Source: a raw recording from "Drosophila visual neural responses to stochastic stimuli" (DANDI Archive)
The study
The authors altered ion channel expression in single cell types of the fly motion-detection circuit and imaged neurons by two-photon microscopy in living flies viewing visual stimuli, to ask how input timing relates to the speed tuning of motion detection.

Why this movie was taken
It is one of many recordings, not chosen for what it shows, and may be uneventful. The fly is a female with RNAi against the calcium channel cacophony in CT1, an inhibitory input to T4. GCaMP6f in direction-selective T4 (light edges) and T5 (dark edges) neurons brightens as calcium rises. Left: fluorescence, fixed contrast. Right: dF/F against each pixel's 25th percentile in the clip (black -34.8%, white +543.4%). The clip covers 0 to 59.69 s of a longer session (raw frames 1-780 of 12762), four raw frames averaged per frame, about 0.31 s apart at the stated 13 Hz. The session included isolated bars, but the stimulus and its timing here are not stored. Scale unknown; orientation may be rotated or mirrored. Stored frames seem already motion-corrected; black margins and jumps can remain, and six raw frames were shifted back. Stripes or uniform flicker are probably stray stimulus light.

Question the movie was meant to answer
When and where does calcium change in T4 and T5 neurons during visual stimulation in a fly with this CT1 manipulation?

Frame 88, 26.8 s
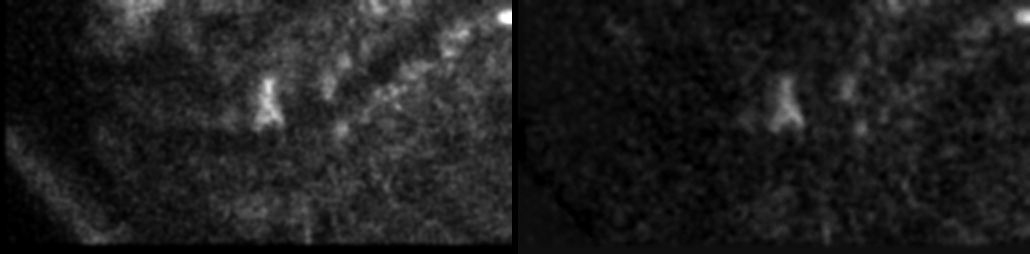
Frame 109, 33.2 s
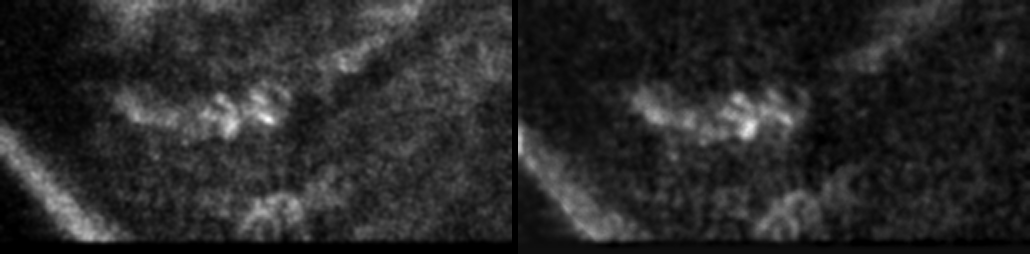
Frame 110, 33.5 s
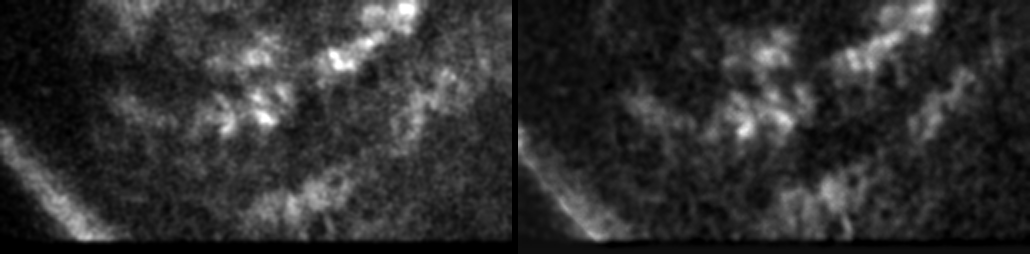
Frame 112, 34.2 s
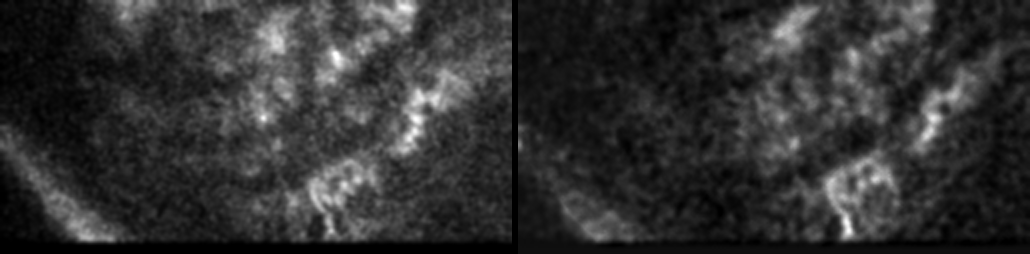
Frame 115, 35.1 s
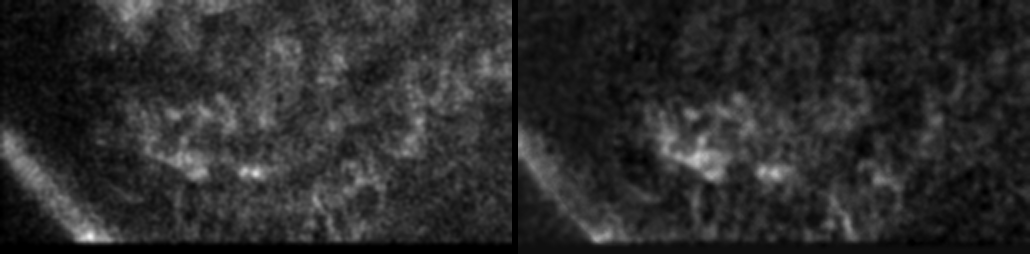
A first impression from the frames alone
What looks like the same forked terminal responds strongly in two darkening sweeps that run in opposite directions. The inverted-Y structure at 25.5-27.1 s and the one at 46.8-47.7 s occupy nearly the same place in the close-ups and have the same shape. Activity moved outward around the first and toward the strip around the second, yet the forked group was the standout response both times, more strongly in the second. It outlasted many of its neighbours both times. From established knowledge, a T5 terminal should strongly favour one direction. Either the order of recruitment does not give the true edge direction, or two overlapping cells share the site, or this unit is weakly direction selective. The last is relevant because CT1 inhibits T5, but this movie does not show a knockdown effect.

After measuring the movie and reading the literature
One dark-edge site answers two opposite sweeps
In one of six flies, one small forked structure in the motion-vision centre lit up about equally in two dark sweeps that recruited the surrounding tissue in opposite orders; whether it is one cell, and why it shows so little preference, was not tested.

What cannot be settled comes first. Preferred direction and cell identity are untested: the stimulus is not stored, each sweep occurs once, and there is no depth stack. The selectivity of single units in the structure's own layer was not measured.

What is seen is one site, in one of six movies, responding in two of two dark sweeps. A forked structure brightens at frames 84-90 and 152-158. After alignment the images correlate at 0.93, yet a vertical offset of 1.6 display pixels remains, about three times the within-episode scatter, and a second component appears late in the second episode. It is the same site to about one raw pixel, not proven to be one cell.

The dark margin acts as a light meter, with a similar cycle in six flies. In this fly it dims over frames 68-85.5 and 147-163.5, around both responses. Light-sweep responses are a quarter to a third as large after neuropil subtraction, but larger without it (1.51 and 0.95).

The dimmings recruit tissue in opposite orders, clearly below the dark gap and weakly above it, where the structure lies. Dark-sweep peak times sum to 238, as for the structure, consistent with a receptive field crossed by reversed sweeps. Light sweeps do not show this: the correlation is near zero and the structure's sum is off by 12 frames. Opposite recruitment holds in five of six flies.

The claim of long duration is mild (1.3 and 1.6 s against 1.23 s), and 'stronger second' is limited by saturation.

Could processing make this? Averaging four raw frames limits timing to 0.31 s, and a thick optical section with smoothing could merge neighbouring terminals, which is the overlap rival. Display clipping can make unequal peaks look equal. None would create the repeated shape. The clip is an excerpt, the first 60 s of a much longer session.

Why both sweeps? The structure lies in an inner band whose average preference is near zero, so an off-axis layer is plausible (35%). But it is about four times brighter than its layer's mean, and mixed selective cells give the same average. Overlapping cells are equally likely (35%), a weakly selective cell less so (15%).

No knockdown effect is shown. This fly has the largest share of two-sweep blocks (58 of 306), but the other CT1 flies have 12 of 161 and 0 of 4, against 44 of 308 and 43 of 353 in controls. The nearest opened paper, PMC5582866, reports mean edge selectivity near 0.8; what is new is one exception. The source paper could not be opened.

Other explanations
(a) Two or more overlapping, selective cells: about 35%, not separable from the leading account here. For: 3-SD offset in y, altered foot, extra late component, dense terminals, thick optical section. Against: one dominant component, r 0.93.
(b) One cell weakly selective along the sweep axis by natural variation: about 15%. For: near-equal amplitude and dark-sweep timing that fits one receptive field. Against: published mean selectivity for edges about 0.8 (PMC5582866); one trial each.
(c) CT1 knockdown weakened null suppression: about 5%. For: CT1 inputs T5's leading side (PMC8371135); this fly has the largest share of blocks above 1 in both sweeps, 58 of 306 (0.19, including the Y), against 44 of 308 and 43 of 353 in controls. Against: the other CT1 flies have 12 of 161 and 0 of 4; share with DSI below 0.2 is 0.25, 0.15, 0.00 (CT1) and 0.23, 0.27 (controls).
(d) Same direction in both sweeps: about 5%. Against: reversed order here; light and dark preference maps correlate in this fly (r 0.36, p 0.003) and one control (0.36, p 0.018). But 4 of 6 flies are not significant (p 0.08, 0.14, 0.19, 0.43).
(e) Artefact creating the shape or the response: below 1%. Remainder: other.

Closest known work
Nearest: PMC5582866 (passages opened), direction selectivity of T4 and T5 terminals by layer, about 0.8 on average for gratings and for edges. Same: T4/T5 calcium imaging, opposite directions compared. Differs: averages over flies. What is left as new is one site with an index near 0.07 in one fly, two trials.
PMC8769539 (passages opened): GCaMP6f T4/T5 terminals, ON and OFF edges, continuous tuning. Differs: full direction tuning, no CT1 manipulation.
PMC6917495 (passages opened): T5 voltage, relatively wide tuning, depolarization also in the null direction. Differs: narrow bars, no calcium.
PMC5047565 (passages opened): regions shared by diagonal and component directions. Differs: area-level.
PMC8371135 (passages opened): CT1 as T5 leading-side input. PMC13211874 (passages opened): blocking C2 raises null responses; not CT1. PMC10522332 (passages opened): no relevant CT1 data found.

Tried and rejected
Unaligned comparison gave an apparent 3.5 px sideways offset; background registration reduced x to about 1 px but left -1.6 px in y. Whole-field peak-time correlations mix layers, so depth and arc coordinates were used. The receptive-field reversal test worked for dark sweeps and essentially failed for light ones. The amplitude ratio is limited by saturation. One script failed on a library argument and was rewritten.
Not run: unit-level selectivity within the Y's layer. Not possible here: orthogonal edges, repeats, stimulus log, depth stack.

